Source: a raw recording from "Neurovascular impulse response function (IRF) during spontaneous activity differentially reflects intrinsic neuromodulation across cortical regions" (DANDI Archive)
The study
The authors image the dorsal cortex of awake, head-fixed mice to compare spontaneous neuronal calcium, neuromodulator release and haemoglobin, while pupil, whisking and body movement track arousal.

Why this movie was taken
It is one of many resting-state recordings, not chosen for its content; no stimulus. Female Thy1-jRGECO1a mouse with EEG electrodes, windows over both hemispheres, anterior up (the picture may be rotated or mirrored). Left: neuronal calcium (jRGECO1a). Middle: norepinephrine (GRAB-NE). Right: total haemoglobin (blood volume). All show the same field as change from each pixel's clip median; brighter is more. Black to white: calcium -5.6 to +13.0% dF/F, GRAB -5.9 to +3.1% dF/F, haemoglobin -2.0 to +3.6 uM. Population signals; single cells are not resolved. Clip 0-54 s, 181 frames, 0.3 s apart; in the middle and right panels every second frame is interpolated. Fluorescence was corrected for haemoglobin absorption, but vessel artefacts can remain; motion and bleaching are uncorrected. Scale not recorded. Recorded separately: pupil 60% of eye diameter at the start, falling to about 38% by 28 s, rising from about 42 s to 58%; whisking and body movement are highest after about 42 s.

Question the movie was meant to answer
How do spontaneous calcium, norepinephrine and blood volume vary over time and across cortex, and does their relationship depend on neuromodulatory state?

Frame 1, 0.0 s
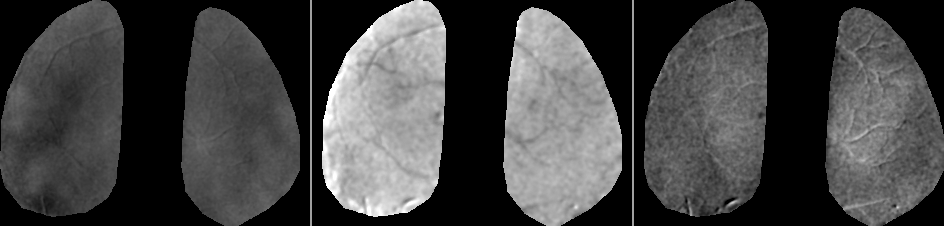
The dorsal cortex of an awake mouse is working here without any stimulus, and three linked parts of it are reported at once. jRGECO1a, driven by Thy1 mainly in excitatory pyramidal neurons, reports their pooled calcium, a proxy for spiking and dendritic activity. GRAB-NE reports extracellular norepinephrine, released by the widely branching axons of the brainstem locus coeruleus. Total haemoglobin reports how much blood fills the pial and parenchymal vessels. In other work, local firing dilates arterioles within about a second or two, while norepinephrine raises neuronal excitability and can constrict vessels, so blood volume need not follow neurons alone. The recording asks how this coupling shifts as arousal drifts.

The mouse starts fairly aroused, with its pupil at 60% of eye diameter. In other mice, cortical noradrenergic axons track pupil size and movement (PMC10238096), so norepinephrine would be expected to be high. GRAB-NE supports this only weakly: it averages about 0.6% above its clip median in one hemisphere and close to the median in the other, and uncorrected bleaching could inflate an early value. The brightest lateral and posterior rims and the dark vessel lines are probably not local release. Neuronal calcium is near or slightly below its median, with darker patches in lateral cortex and no strong synchronous event. Blood volume is close to its median except in medial cortex of one hemisphere, where tissue holds about 0.6 uM more than the cortical average, possibly left over from earlier activity. The vessels standing out there have paired bright and dark edges, so slight brain motion explains their relief better than dilation.

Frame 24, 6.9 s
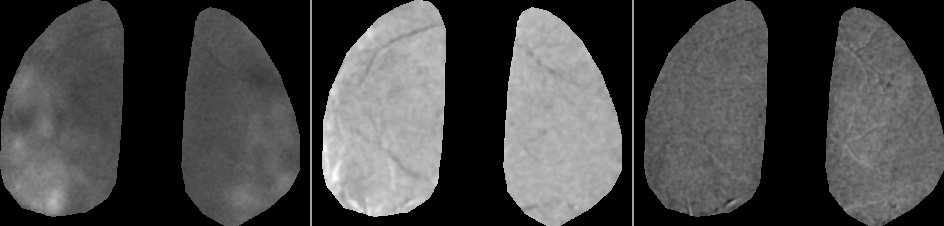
Excitatory neurons are now active in local, short-lived patches rather than as one cortex-wide wave, a pattern seen in other work when mice are fairly aroused. Patches of calcium come and go within about a second: a spot in frontal-central cortex stands out at 4.5 s, calcium is low by 5.7 s, and at 6.9 s several lateral and posterior foci rise together. These probably include somatosensory and visual areas. Weaker foci at roughly matching sites in the other hemisphere suggest callosal or shared thalamic drive.

The norepinephrine signal is not steady: GRAB-NE drops by about 1.5% between 2.4 and 3.0 s in both hemispheres, with vessels dark, and recovers over the next 2 s or so. Blood volume is raised diffusely from 2.4 to 4.2 s, most in the medial cortex that began higher, then falls abruptly to slightly below its median at 4.8 s. The two signals therefore move in opposite directions and neither follows the individual calcium patches, so a real pause in locus coeruleus output, a vascular swing and imperfect absorption correction cannot be separated here. Beneath these swings, the medial excess of blood volume shrinks from about 0.6 to 0.15 uM, consistent with an earlier dilation wearing off. The newest calcium foci are too recent for a vascular response to be expected. Vessel relief sharpens and fades between moments, as expected from brain motion.

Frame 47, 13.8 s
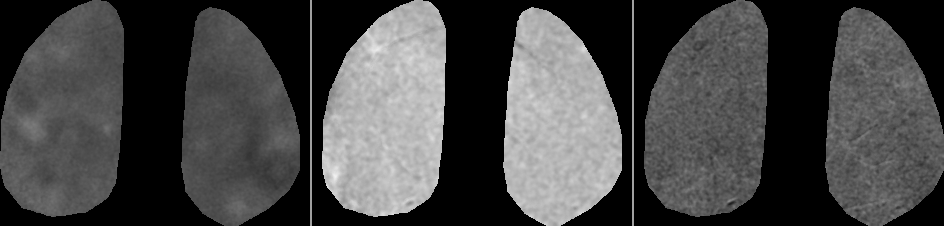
The cortex stays in its patchy, desynchronised mode: excitatory populations switch on locally and switch off within about a second. The posterior foci weaken after 8.1 s, and calcium is low across both hemispheres at 9.3 s. An elongated frontal-central patch, probably motor or frontal somatosensory cortex, flares in one hemisphere at 11.4 s and is gone by 12.6 s, when smaller lateral foci appear on both sides. With no strong partner for the 11.4 s patch, shared drive to the hemispheres is evidently not constant.

GRAB-NE swings by 1.5-2% every few seconds, low at 7.2 and 10.8 s and high at 8.4-9.6 and 12.0 s, and blood volume swings the opposite way at almost the same moments. A medial frontal area, joined across the midline by a ring-like patch, brightens with each high and fades with each low. Clustered release could do this, but locally strong sensor expression or residual haemodynamic contamination is at least as plausible, because the same two areas scale with the whole-cortex signal.

Blood volume averages slightly below its median. After the posterior calcium foci of 6.9-8.1 s, posterolateral tissue stands faintly above the rest until about 9.6 s, in roughly the same places. A weak local vascular response is therefore possible, although brain motion near 9.0 s adds to the pattern.

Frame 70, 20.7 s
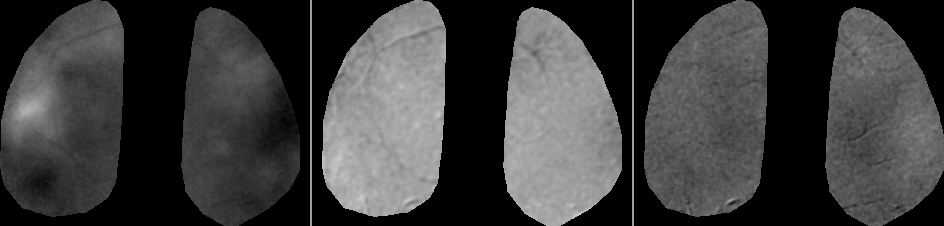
Cortical activity is shifting from small foci toward larger, stronger patches of excitatory firing, with nearby cortex falling well below baseline. Lateral populations, probably somatosensory, rise in both hemispheres at 16.2 s. At 16.8 s one hemisphere's lateral territory fires a strong burst, about 6.6% above its median, with a frontal partner opposite; by 17.4 s a weaker lateral rise has followed on the other side. By 19.5 s that other hemisphere has a broad lateral surge while the first is mostly low, and by 20.7 s the balance has reversed. Shared drive therefore gives way to alternation. As the pupil is shrinking, growing synchrony as arousal falls is a likely cause.

GRAB-NE falls after 16.2 s to a trough near 18.0 s, rebounds to a peak at 19.8 s and is near its median again by 20.7 s. Blood volume does the reverse, peaking diffusely at 18.0 s and lowest at 19.8 s. These swings are too quick and reversible to follow the steadily shrinking pupil, and noradrenergic constriction is hard to argue for when no lag is visible. The medial frontal patch and ring again brighten with the whole-cortex signal.

A local vascular response does emerge from these diffuse swings. Over the lateral territory that surged at 19.5 s, blood volume sits level with the rest of cortex at 19.2 s but about 0.5 uM above it by 20.4 s. That timing and place fit arterioles dilating to local firing.

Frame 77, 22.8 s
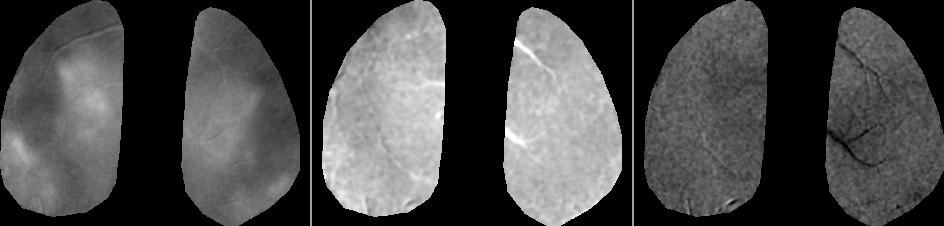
The cortex passes from a spreading lateral surge through a brief, shared lull into a broad bilateral burst of excitatory firing. The surge at 20.7 s breaks up quickly: by 21.0 s its lateral territory is well below baseline, and activity lies anterior and medial to it, then weakens by 21.3 s. A travelling wave with refractoriness or inhibition behind it would explain this, though sequential activation is possible. Foci pass to the other hemisphere at 21.6 s, and both are low at 22.2 s. By 22.8 s medial cortex rises on both sides, with separate posterolateral foci and low cortex between. This resembles low-arousal synchrony, probably through callosal or thalamic drive.

Norepinephrine signal dips slightly, then rises as blood volume falls. Medial vessels turn bright in GRAB-NE and dark in haemoglobin, so much of their contrast is probably residual blood contamination, whether from vessel emptying or motion.

The lateral blood-volume rise that followed the 19.5 s surge stays about 0.3-0.4 uM above the rest of cortex until 21.6 s and is gone by 22.8 s, the rise and fall within about 3 s expected of a transient dilation. The opposite lateral territory, which surged at 20.4-20.7 s, gains a smaller excess of roughly 0.2 uM from 21.0 to 22.2 s, so local neurovascular coupling is present, though small beside the diffuse swings.

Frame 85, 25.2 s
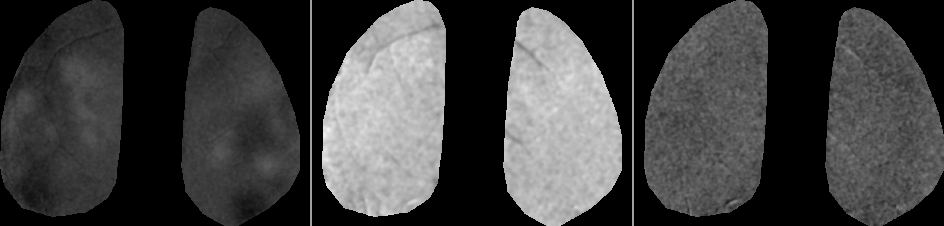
The bilateral burst is handed between excitatory populations and then collapses into a cortex-wide lull, and this time a faint vascular imprint follows it. The anterior part of the medial activity fades while a more posterior medial focus, already faint at 22.8 s, grows in place to a peak near 23.7 s, with a broader partner in the other hemisphere. That fits sequential recruitment with shared callosal or thalamic drive better than a travelling wave. The lateral territory stays low until this ends; by 24.3 s a small focus fires at its edge. At 25.2 s calcium is low nearly everywhere, with only weak foci remaining, probably a down-like phase of low-arousal synchrony.

Blood volume rises briefly, and most of the rise is diffuse. At 24.0-24.6 s, however, about 1.2-1.8 s after the burst began, medial cortex on both sides holds up to 0.6 uM more than the lateral cortex that stayed silent. This matches the earlier burst and fits arterioles dilating to local firing.

GRAB-NE drops to a low at 23.4 s and recovers by 25.2 s despite the shrinking pupil, opposite to blood volume and without a clear lag. Noradrenergic constriction would need a delay, so residual haemoglobin absorption is likely. It may not be the whole story: in another mouse carrying a norepinephrine-insensitive sensor, vessel-shaped artefacts appeared but this fast diffuse mirroring did not.

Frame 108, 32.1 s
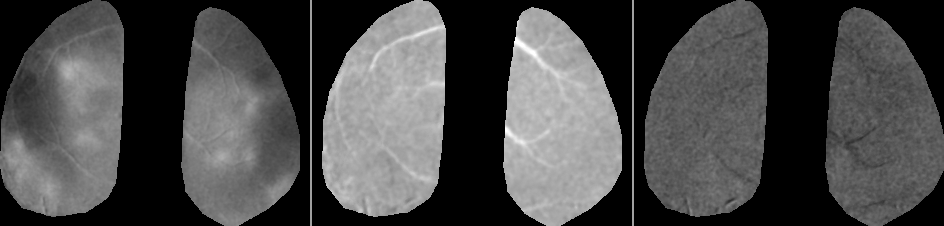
With the pupil at or near its smallest, excitatory cortex now alternates between large lateral and medial-posterior territories, largely in step across hemispheres. Medial calcium rises on both sides at 26.4 s while lateral cortex, probably somatosensory, is suppressed. Less symmetric foci follow, then anterolateral populations flare bilaterally at 29.7 s as posterior cortex falls quiet. After a lull at 30.9 s, a stronger burst fills medial and posterior cortex at 32.1 s, again sparing lateral cortex. Growing thalamocortical and callosal synchrony at low arousal probably drives this, with local inhibition or refractoriness possibly silencing lateral cells.

GRAB-NE averages slightly lower than in the opening seconds, but it keeps swinging, with lows at 27.0 and 30.0 s and a rebound to about 0.6% above its median at 31.8 s although the pupil is still small. A sustained fall in locus coeruleus output is therefore not demonstrated, and bleaching could explain the slow part. Near 32 s, vessels are bright in GRAB-NE, fainter in calcium, and some are dark in haemoglobin. That fits vessels holding less blood and imperfect absorption correction, not local norepinephrine release.

Blood volume shows only faint spatial echoes of the calcium patches about a second later, much smaller than its diffuse swings, and the 32.1 s burst is too recent to judge.

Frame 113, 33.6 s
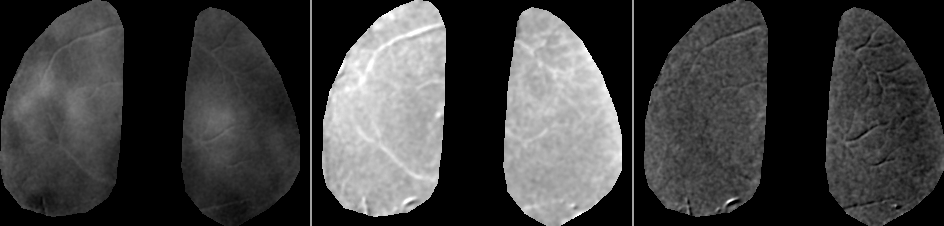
The bilateral burst in excitatory cortex peaks and then collapses within about half a second, and blood collects briefly over the territory that fired. Medial and posterolateral populations are strongest at 32.4 s, fade together at 32.7 s, and calcium is weak and nearly even by 33.0 s. At 33.3 s one hemisphere's posterolateral cortex, active 0.9 s earlier, falls far below baseline, while the other hemisphere keeps a small posterolateral focus. This resembles a local down-like state, probably from lost recurrent drive, inhibition or refractoriness, and it largely recovers by 33.6 s. Activity then restarts asymmetrically: anterolateral and central patches on one side, a medial focus in otherwise low cortex on the other.

At 33.0 s, about a second after the burst spread, medial cortex on both sides holds roughly 0.4 uM more blood than the silent lateral cortex, closely repeating the burst's shape. That is a small local neurovascular response. It is soon overlaid by a diffuse fall in blood volume at 33.6 s.

GRAB-NE rises as blood volume falls, although the pupil stays small, which argues against a locus coeruleus burst tied to arousal; residual haemoglobin absorption is likely, while constriction is not excluded. Paired bright-dark vessel edges indicate motion.

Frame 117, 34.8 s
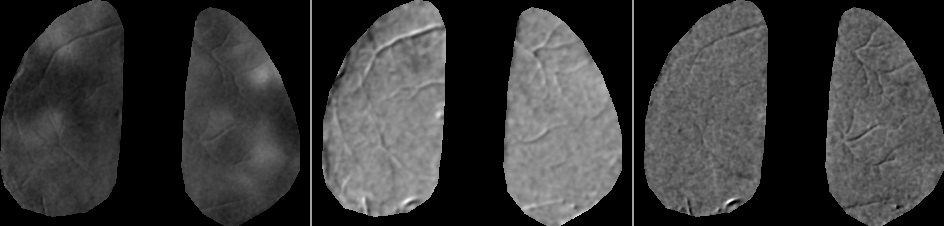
Excitatory cortex briefly returns to even, moderate activity, then breaks into separate foci. By 33.9 s the earlier patches have merged into a broad bilateral rise, with one small lateral focus. At 34.2 s the lateral territory of one hemisphere, active 0.6 s before, is suppressed, again consistent with inhibition, refractoriness or lost recurrent drive. By 34.8 s anterolateral and more posterior foci light up on both sides, the strongest opposite the suppressed hemisphere. Their rough symmetry suggests shared thalamic or callosal drive.

Blood volume climbs diffusely from 33.6 s. It includes lateral cortex that was quiet in the 32.4 s burst and no longer resembles that burst's shape, so this climb is more likely one phase of the diffuse swings seen throughout the small-pupil period than a delayed response to the burst.

GRAB-NE stays high until 34.2 s, with the frontal ring reappearing, then drops sharply. Because blood volume rises first, relief from noradrenergic constriction is unlikely to have started that rise. Fading bright vessels support residual haemoglobin contamination, but this lag shows that simple mirroring is incomplete; motion or genuine decline may contribute.

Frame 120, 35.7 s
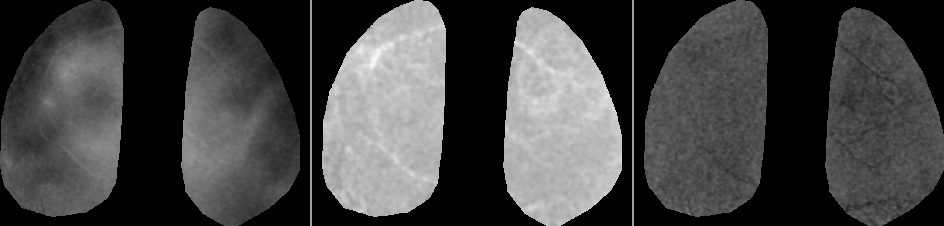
Excitatory activity flips from lateral to medial cortex within about 0.6 s, consistent with low-arousal synchrony while the pupil stays small. At 35.1 s one hemisphere's lateral territory, probably somatosensory, fires a strong surge, with a weaker, more posterior partner opposite. By 35.4 s the surge has collapsed and medial cortex on both sides lies well below baseline. At 35.7 s that silenced medial cortex fires bilaterally while lateral cortex goes low. Because medial calcium was only moderate before its silence, refractoriness after a local burst explains that silence poorly. Inhibition or withdrawn thalamocortical drive, then a shared rebound, is more likely, though unproven.

Norepinephrine rises as blood volume falls diffusely, the frontal ring returns, and vessels are bright in GRAB-NE but dark in haemoglobin. This mirroring again favours residual haemoglobin contamination; constriction remains possible, but interpolation hides short lags. Blood volume shows no local lateral response yet, and it is too soon to expect one.

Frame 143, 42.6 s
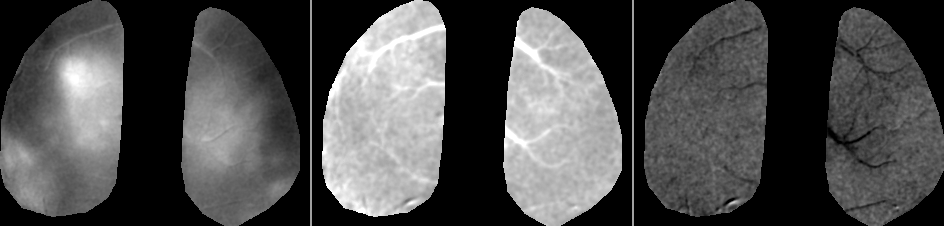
Low-arousal alternation in excitatory cortex gives way to a deep lull, then a strong burst as the animal begins to rouse. Lateral populations, probably somatosensory, fire on both sides at 36.9 s. By 38.1 s much of that territory is far below baseline while medial cortex is moderately active, consistent with inhibition or withdrawn recurrent drive. Anterolateral and lateral populations fire strongly on both sides again at 39.9 s, with medial and posterior cortex low. From 40.8 to 41.4 s calcium is low nearly everywhere, broken only by weak foci, and by 41.4 s most deeply in posterior cortex of both hemispheres, resembling a widespread down-like state. By 42.6 s frontal-central and medial cortex surges, much more strongly in one hemisphere, with posterolateral foci. The pupil starts widening at about 42 s, so arousal or movement may drive this, but rebound from the lull could too.

Blood volume is low overall but keeps a local answer to the lateral firing. In the hemisphere with the clearer vascular signal, lateral cortex gains about 0.4 uM over the rest at 37.8 s, roughly a second after the 36.9 s surge, and again at 40.8 s after the 39.9 s surge. Both fit brief arteriolar dilation.

GRAB-NE peaks at 36.0 s, dips at 39.0 s, peaks again at 40.2 s with the frontal ring, dips and recovers by 42.6 s. Release preceding pupil dilation is plausible, yet blood volume is low at these highs. Vessels bright in GRAB-NE and dark in haemoglobin again suggest contamination, motion or constriction.

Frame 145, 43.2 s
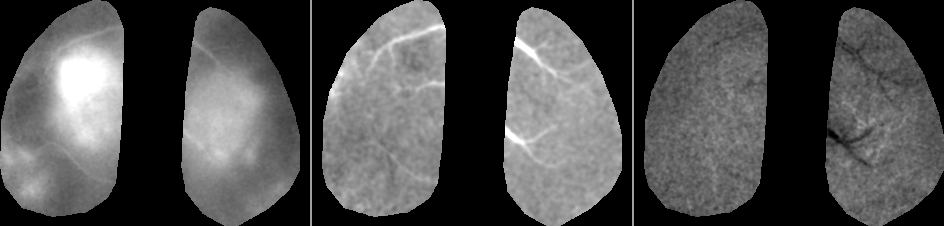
Excitatory neurons in one hemisphere's frontal-central cortex, probably motor or forelimb somatosensory, sustain and enlarge their burst instead of collapsing within half a second as many earlier ones did. By 42.9 s the patch has spread posteriorly and its calcium exceeds the display ceiling, so its true peak is hidden. The opposite hemisphere fills a broader, weaker central-medial territory, while posterolateral foci persist on both sides. With the pupil starting to widen and movement increasing, arousal or motor-related drive probably sustains the burst, added to shared callosal or thalamic input.

GRAB-NE falls diffusely despite the widening pupil, while blood volume rises and vessels lose their dark contrast. This mirroring fits changing haemoglobin absorption better than a locus coeruleus drop. A faint GRAB-NE dip overlaps the front of the burst. Part of the blood-volume rise is diffuse, but in the strongly firing hemisphere medial cortex already holds about 0.6 uM more than its quiet lateral cortex at 43.2 s, so a local dilation has probably begun within a second of the burst's start. The more weakly firing hemisphere shows no such local rise yet.

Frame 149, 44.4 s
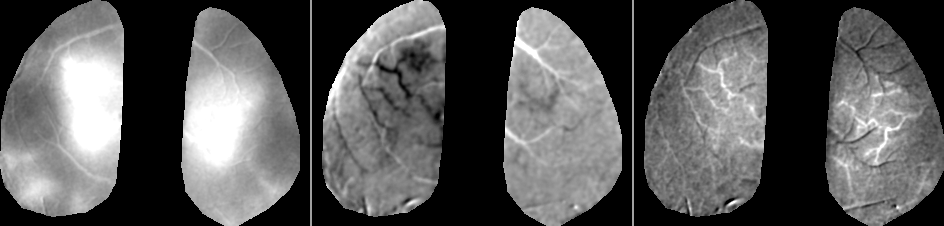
The cortex now gives its clearest neurovascular response so far: surface vessels over the active excitatory populations fill with blood, probably as arterioles dilate. Between 43.2 and 43.8 s, about a second after the burst was first seen, branching vessels in central-medial cortex of both hemispheres brighten in haemoglobin and keep doing so, and medial blood volume there gains about 1 uM in the first 0.6 s alone, with a slower rise after that. Other large vessels stay dark, perhaps veins that have yet to receive the extra blood. The steady, branch-specific growth argues against motion alone, which still affects the posterior edge. Arousal or movement could also help dilate the vessels.

Excitatory firing dips briefly at 43.5 s in the more strongly active hemisphere, then recruits broadly, exceeding the display ceiling on both sides by 44.4 s; recurrent and arousal-related drive probably sustain it.

In one hemisphere, GRAB-NE darkens along these vessels and in the medial frontal patch, probably because absorption is imperfectly corrected. This makes clustered release there, which I suggested earlier, less likely. The other hemisphere's vessels barely darken, so the contamination is uneven and true norepinephrine remains uncertain.

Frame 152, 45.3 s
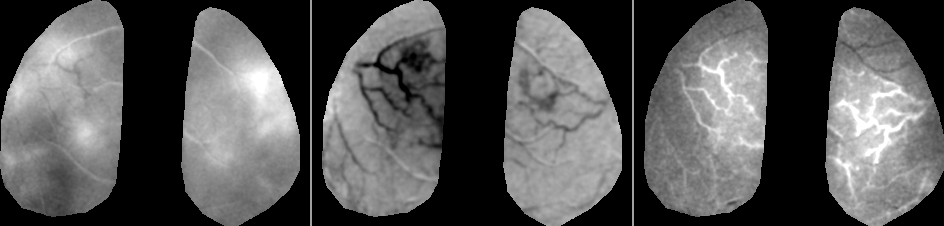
The medial burst breaks up and firing moves outward while its vascular response keeps growing, as expected if activity triggers a slower dilation. Medial calcium starts to shrink in one hemisphere by 44.7 s, has fallen by about a quarter on both sides at 45.0 s and is roughly half its earlier level by 45.3 s. Excitatory cortex as a whole is not yet quieter at 45.0 s, because lateral populations that had been low are recruited at that moment. The branching medial vessels fill further through 45.3 s, most strongly in the hemisphere whose burst faded first. Some previously dark central vessels lose contrast, perhaps as veins receive blood, although motion could also do this. Arousal may add to the dilation.

In one hemisphere the newly active cortex forms a lateral band at 45.0 s, strongest posterolaterally, then an anterolateral patch at 45.3 s as posterolateral activity halves. A travelling wave or sequential drive could explain this; the other hemisphere's lateral cortex responds more weakly.

GRAB-NE now darkens along the filling vessels in both hemispheres, strengthening the absorption explanation. Away from those vessels, lateral GRAB-NE recovers slightly on both sides at 45.0 s. Genuine release as the pupil widens is possible, but the rise is small.

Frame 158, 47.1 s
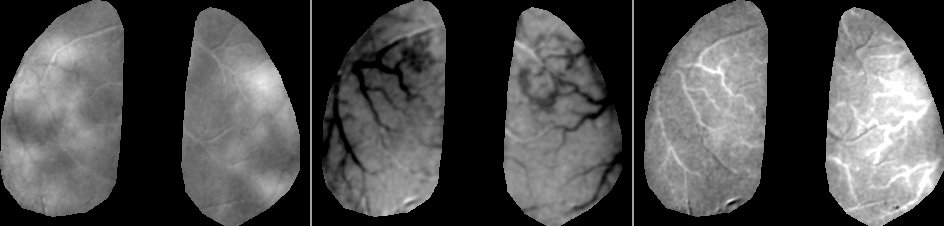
The vascular response now spreads from medial into lateral cortex, following the path excitatory activity took. In the hemisphere with the stronger lateral firing, lateral blood volume more than doubles between 45.0 and 45.6 s, within about a second of that firing, and reaches about 2.6 uM above its median by 46.8 s. The other hemisphere's lateral vessels fill later and less, clearly so only from 46.8 s. Medial vessels begin to empty after 45.6 s, most in the hemisphere whose calcium burst was longest. This fits arterioles dilating after the lateral firing at 45.0-45.3 s, then relaxing where firing ended first. A wider arousal-related dilation, or dilation conducted along vessel walls, could also contribute, because blood volume rises diffusely in the more strongly filled hemisphere.

Excitatory calcium stays about 4-5% above its median on average but concentrates in smaller foci. One posterolateral population fires from 45.6 s and wanes by 47.1 s; its opposite counterpart peaks slightly later, near 46.5 s, and fades over the next half second, suggesting loosely shared drive. An anterolateral focus persists in one hemisphere.

GRAB-NE darkens sharply along the filling lateral vessels and, more weakly, in nearby tissue. The slight lateral recovery seen at 45.0 s is therefore not sustained, and imperfect absorption correction remains the likelier reading.

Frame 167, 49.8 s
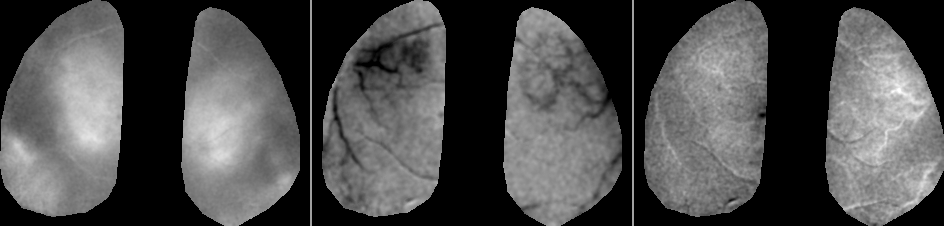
The vascular response passes its peak and relaxes, and excitatory cortex then re-synchronises in a new bilateral burst. Lateral vessels in the more strongly perfused hemisphere fill most at 47.4 s, about 2 s after the lateral firing, then drain quickly between 48.0 and 48.6 s. This rise and fall fits transient arteriolar dilation, although strong motion near 48.0 s, probably from the animal moving, blurs its exact timing.

Excitatory firing stays patchy until 49.2 s: an anterolateral focus persists in one hemisphere, while lateral and medial territories of the other are low, separated by a moderately active strip. By 49.8 s medial cortex fires broadly on both sides while lateral cortex stays low, probably through shared thalamic or arousal-related drive. Blood volume cannot yet reflect it.

GRAB-NE rebounds diffusely as blood volume falls; contamination and genuine release with the widening pupil are both possible. Its frontal vessels stay dark although their haemoglobin signal has faded, so total blood volume alone does not explain the artefact; oxygenation changes may contribute.

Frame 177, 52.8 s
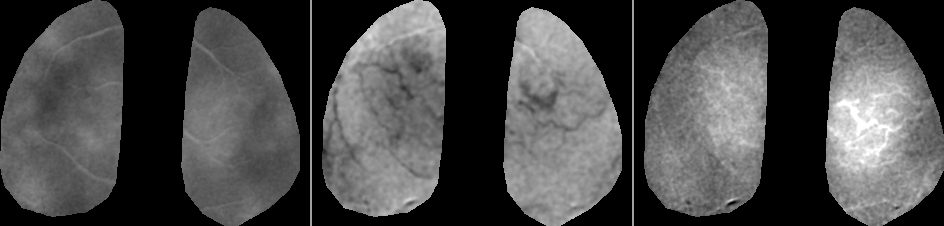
The cortex repeats the neurovascular sequence with a closer spatial match: a sustained medial burst of excitatory firing is followed by blood filling the same territory. Medial populations fire on both sides for nearly 3 s, strongest between about 50.1 and 51.3 s, then drop abruptly after 52.5 s to a weak, patchy level. Lateral cortex stays mostly low apart from a brief shared rise at 50.4 s. High arousal and movement probably help sustain the drive. A small focus at the burst's lateral edge in one hemisphere flashes at 50.7 s and is gone by 51.3 s, perhaps whisker-related somatosensory cortex.

Central-medial blood volume climbs from about 50.4 s, within a second of the burst first being seen, as surface vessels fill and then a diffuse tissue rise follows, probably as blood reaches smaller vessels. The response outlasts firing, and by 52.2 s it is about 1 uM larger in one hemisphere although both fired strongly, so calcium alone does not set its size.

GRAB-NE darkens on both sides at 51.6-52.2 s, most in medial tissue of the less-filled hemisphere, then recovers by 52.8 s while blood volume remains raised. Total haemoglobin alone cannot explain this; oxygenation, motion or real norepinephrine changes may contribute.

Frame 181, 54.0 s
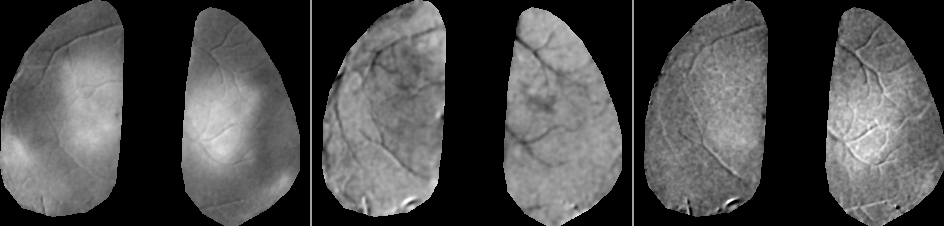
Excitatory cortex re-ignites in the same medial territory while the blood response to the previous burst is still subsiding. Firing is scattered at 53.1 s, with small lateral foci and a suppressed posterior area in one hemisphere. Medial populations then rise together on both sides from 53.4 s and surge by 54.0 s, with posterolateral foci while lateral cortex stays low. Shared thalamic, callosal or movement-related drive probably synchronises them. Because the pupil is now wide, my earlier link between this medial-lateral opposition and low arousal was too exclusive.

The central-medial surface vessels lose blood-volume signal by 53.4 s, while a diffuse tissue rise lingers. Arterioles probably relax first while smaller vessels stay filled. The new burst is too recent for a vascular response; the sharp vessel relief in all three signals at 54.0 s indicates brain motion.

GRAB-NE's medial darkening eases as those vessels drain, without a clear norepinephrine surge. Contamination fits, so release at this high arousal remains unresolved.

